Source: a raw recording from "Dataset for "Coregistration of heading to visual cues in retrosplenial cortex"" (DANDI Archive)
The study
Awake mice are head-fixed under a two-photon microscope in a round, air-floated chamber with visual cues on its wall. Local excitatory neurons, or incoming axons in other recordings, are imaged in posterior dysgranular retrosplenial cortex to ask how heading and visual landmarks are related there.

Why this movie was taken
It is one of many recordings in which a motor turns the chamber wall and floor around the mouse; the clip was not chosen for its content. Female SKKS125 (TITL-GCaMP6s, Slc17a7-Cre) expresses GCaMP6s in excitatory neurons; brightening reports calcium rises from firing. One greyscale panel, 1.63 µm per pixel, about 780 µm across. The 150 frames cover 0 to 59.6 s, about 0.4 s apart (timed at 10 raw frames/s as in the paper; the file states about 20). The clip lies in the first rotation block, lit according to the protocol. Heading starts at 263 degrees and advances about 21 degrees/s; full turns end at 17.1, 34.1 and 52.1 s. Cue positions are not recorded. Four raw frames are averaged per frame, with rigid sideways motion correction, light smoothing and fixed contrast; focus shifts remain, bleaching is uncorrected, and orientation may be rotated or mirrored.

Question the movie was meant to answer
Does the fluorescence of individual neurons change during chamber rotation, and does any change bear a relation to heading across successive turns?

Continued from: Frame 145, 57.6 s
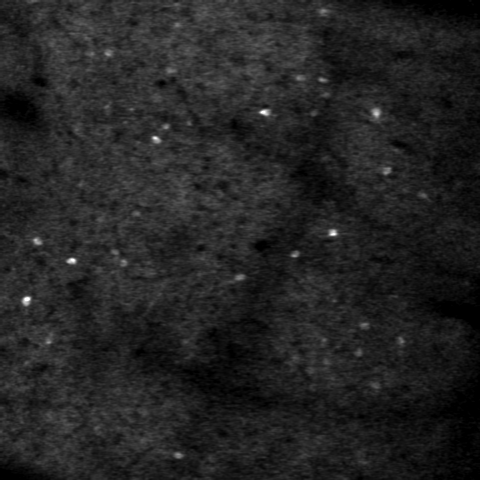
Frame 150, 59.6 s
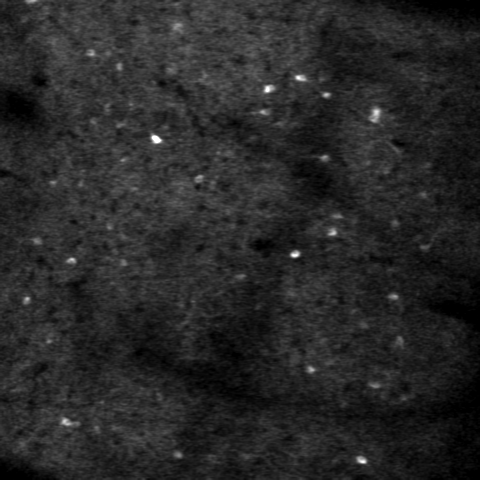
Neurons replace one another again as heading advances from about 27 to 69 degrees, ending the broad loss of signal. Above centre, one neuron is faint at 58.0 s, bright by 58.4 s, near 43 degrees, and stays bright, while the cell just below it fades. A neuron right of centre strengthens in the same step, and another at the lower edge emerges at 58.4 s and brightens by 58.8 s, as calcium loading would produce.

Processes also appear beside the upper-right neuron around 58.4 s, so another depth shift probably contributes. The left-edge neurons fade more gradually, which better fits calcium clearance. The long-saturated cell left of centre brightens again, in step with the shared recovery.

The lower-left riser due near 58.6 s shows no repeat: that pair stays dim. Individual fluorescence clearly changes during rotation, but across three full turns drift leaves heading tuning neither shown nor excluded.

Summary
Excitatory retrosplenial neurons fire in bursts, and calcium entering their cell bodies brightens GCaMP6s, then clears over a second or more. During three full turns and the start of a fourth, the visibly active group kept changing. The first turn is the cleanest, because the imaged depth stayed steady: one of a close pair rose by 6.0 s and two adjacent cells lit in sequence between 14 and 16 s, while others faded. From about 18 s the imaged depth probably shifted, furthest near 21.6 s, and most cells dimmed towards 24.8 s. A second brief excursion came at 30 to 31 s. The plane then moved partly back, and many cells, some lost since about 20 s, were visible again by 49.6 s. Another broad loss ran from 54.8 to 57.6 s before cells rose.

The brightest neuron left of centre is one cell throughout. It is saturated in the first turn, falls to about a quarter near 23 s and recovers at 25.2 s. Smaller dips near 30.8, 41.6 and 57.6 s accompany dimming of many other cells.

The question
Partly. Individual fluorescence does change during rotation: neighbours diverge at 6.0 and 12.4 s, single cells rise at 11.6 and 40.8 s, and a brief burst rises and fades between 52.8 and 54.8 s. A similar share of cells also changes in a recording of the same mouse in a nearly still chamber, so change alone does not show that rotation drives it.

A relation to heading is not shown. Across about 210 changing cell bodies, activity matched by heading was no more alike between turns than activity at mismatched headings: mean similarity was -0.15 for turns one and two, -0.09 for two and three, and 0.10 for one and three. The same comparison gave weak but consistent repeats in another mouse. Rechecks near 18.7, 23, 25, 28.7, 31.5 to 32.5 and 58.6 s found no clear repeat, and that near 45 s was partial. The best candidate is a neuron right of centre that began to rise near 180 degrees at both 13.2 and 47.6 s, but not on the second turn, when the plane was displaced. With so many cells, several such matches are expected by chance. Depth drift and saturation mean that tuning in a few cells is not excluded.

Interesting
1. Touching neurons can report different activity. In the lower-left pair, with the depth steady, the left cell loses about half its signal near 8.8 s while the right stays bright. Different inputs are likely. Later, both are lost at 28.8 s and the left dominates at 49.6 s, which slight depth differences could also produce. Moderate confidence. Volumetric imaging with a stable red marker would separate these.

2. The brightest neuron is saturated at almost every heading, and its dips follow those of its neighbours. It may fire persistently, or have high resting calcium or excess indicator. The brightness is certain, the cause unknown. Lower laser power, a check for indicator in the nucleus and targeted electrical recording would help.

3. Broad dimming occurred near 19 to 25 s, after 39.2 s and at 54.8 to 57.6 s, the onsets falling roughly between 305 and 20 degrees, but the first pass through those headings showed none. Three neurons on the left brightened together as the first and last of these losses began, at headings 45 degrees or more apart. Arousal, brain motion or a shared depth change could cause both. Low confidence. Pupil and locomotion tracking, a depth reference and rotation in darkness from different starting headings would test this.

